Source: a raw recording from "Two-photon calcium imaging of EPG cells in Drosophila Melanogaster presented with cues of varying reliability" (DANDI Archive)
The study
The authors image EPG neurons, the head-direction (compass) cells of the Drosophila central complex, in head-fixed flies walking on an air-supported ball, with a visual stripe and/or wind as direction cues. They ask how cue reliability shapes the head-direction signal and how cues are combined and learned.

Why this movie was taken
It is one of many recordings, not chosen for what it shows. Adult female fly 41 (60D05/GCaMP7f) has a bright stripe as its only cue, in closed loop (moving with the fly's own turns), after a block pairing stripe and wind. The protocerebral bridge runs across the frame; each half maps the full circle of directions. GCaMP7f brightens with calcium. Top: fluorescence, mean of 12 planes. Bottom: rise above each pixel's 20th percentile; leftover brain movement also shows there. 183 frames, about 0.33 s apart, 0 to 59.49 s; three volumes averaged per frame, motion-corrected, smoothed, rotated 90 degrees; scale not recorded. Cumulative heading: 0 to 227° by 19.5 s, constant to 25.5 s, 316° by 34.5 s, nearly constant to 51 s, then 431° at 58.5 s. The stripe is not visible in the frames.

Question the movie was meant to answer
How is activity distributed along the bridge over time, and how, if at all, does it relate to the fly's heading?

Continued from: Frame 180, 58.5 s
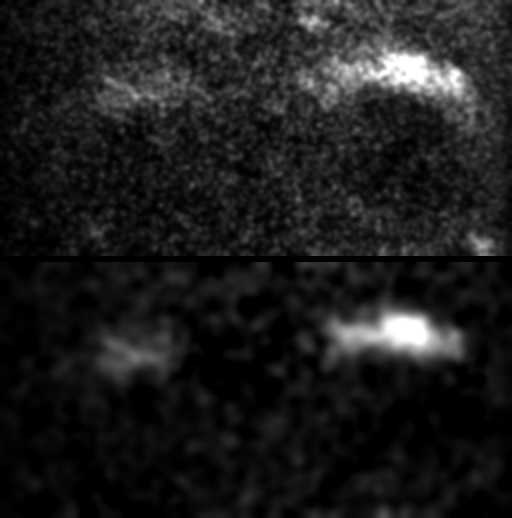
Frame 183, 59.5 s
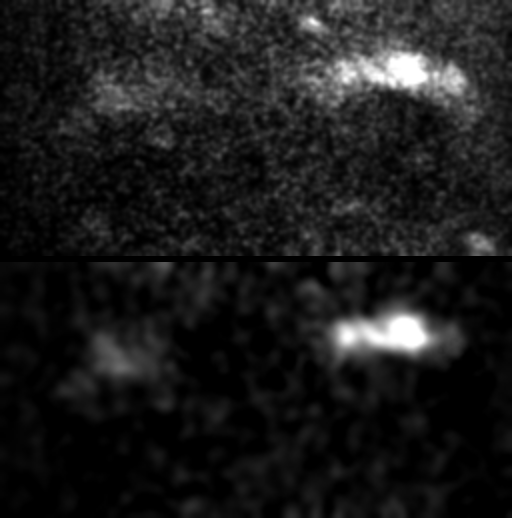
The EPG bump ends the recording by leaning further toward the midline in the brighter half, adding cells ahead and quieting those behind while its leading glomerulus stays active. The midline-side cells dim briefly at 58.8 s, form separate lobes by 59.2 s and brighten sharply by 59.5 s, as the outer tail fades. The partner patch weakens and spreads midline-ward, then gathers outward by 59.5 s with a faint lobe beyond. Both halves therefore finish with the same small rotation, about 15°.

PEN drive probably recruits the leading EPGs while inhibition trims the rear. Depth movement may exaggerate the last step, and no heading is listed after 58.5 s to test it.

Overall, the bump travels during recorded turns, covers about one full circle with the fly and returns to its early place when heading comes round again. During the first long pause it holds still; during the second it fades and slips backward by one glomerulus or more before being restored as the fly turns again. Its offset to heading varies by about 25° (standard deviation). That supports approximate heading tracking, with variable lag, breadth and gain; the stripe's own contribution cannot be isolated here.

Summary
EPG compass cells sustain one activity bump through local excitation and broad inhibition; known PEN input rotates it and ring neurons tie it to the stripe. Each half of the bridge shows a copy.

GCaMP7f first marks a bump in mid-to-outer glomeruli of the brighter half (0 s). It wavers, shifts toward the midline by 4.6 s, dips for one frame (5.6 s), then advances unevenly (6.2 to 14.7 s), at first trailing the fly's turn by 20 to 40° and closing the gap when turning pauses near 14 s. Between 16 and 18.3 s it wraps around: activity fades near the midline and reappears at the outer end of that half, with matching changes in the other. The bump stays dim and in place to 25.8 s, resumes travelling and reaches its early region by 33.0 s. From 35.6 s it weakens, and by about 49 s it has slipped back by one glomerulus or more although heading is fixed. A strong bump reforms around 52 s close to where heading predicts, and leans midline-ward by 59.5 s. Both halves shift the same way throughout.

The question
Largely answered for this minute. Activity forms one localized bump per half, broad, lobed or dim at times. Its position, read from both halves together, follows the recorded heading over a little more than one circle (431° by 58.5 s against about 405° in the bump), with an offset varying by about 25° (standard deviation). Because both mostly increase with time, the correlation alone (about 0.97) is weaker evidence than three events: wrap-around as heading jumps at 15 to 16.5 s, a fixed position during the pause from 19.5 to 25.5 s, and the same pattern at 3.9 s and 58.5 s, when heading was 73° and 71° (431° less one circle). Tracking is imperfect: an early lag, surges out of step with turning (31.7 to 33.0 s, 54 to 56.5 s), and backward drift from about 37 to 49 s. Heading sampled every 1.5 s, dim resting activity, saturated display in the brightest glomerulus and tissue movement limit precision, and the stripe's contribution cannot be isolated.

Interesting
1. The bump fades when turning stops and recovers as it resumes, as in other recordings where amplitude rises with turning speed (PMC5440168). An earlier recording of this fly and a wind recording of another fly show the same. Sure of the pattern, less of the cause: amplitude stays low during the 15 to 16.5 s turn, and structures outside the bridge also change with the pauses, though one of them dims far less than the bump. Compare amplitude with walking speed at matched bump positions, with a calcium-insensitive reference to exclude depth changes.

2. During the second pause the bump drifts back by about 45 to 70° with the stripe still, then is restored within about two seconds of renewed movement. In the other fly it held its place for over 20 s without turning, so drift is not inevitable. Moderately sure of the drift, unsure of cause: low gain may weaken stripe anchoring, or a dim bump may be misread. Record fast heading and walking, dim or remove the stripe during pauses, and test whether drift and recovery change.

3. The two halves differ strongly in brightness, but resting fluorescence differs about as much as the calcium rise, and the same asymmetry appears in the earlier recording of this fly. Uneven expression or depth is therefore likelier than unequal drive. The same caution applies to the glomerulus that seems to stay active from 0 to 8 s: it has a high baseline and saturates the display. Compare relative changes across flies with a co-expressed reference fluorophore.

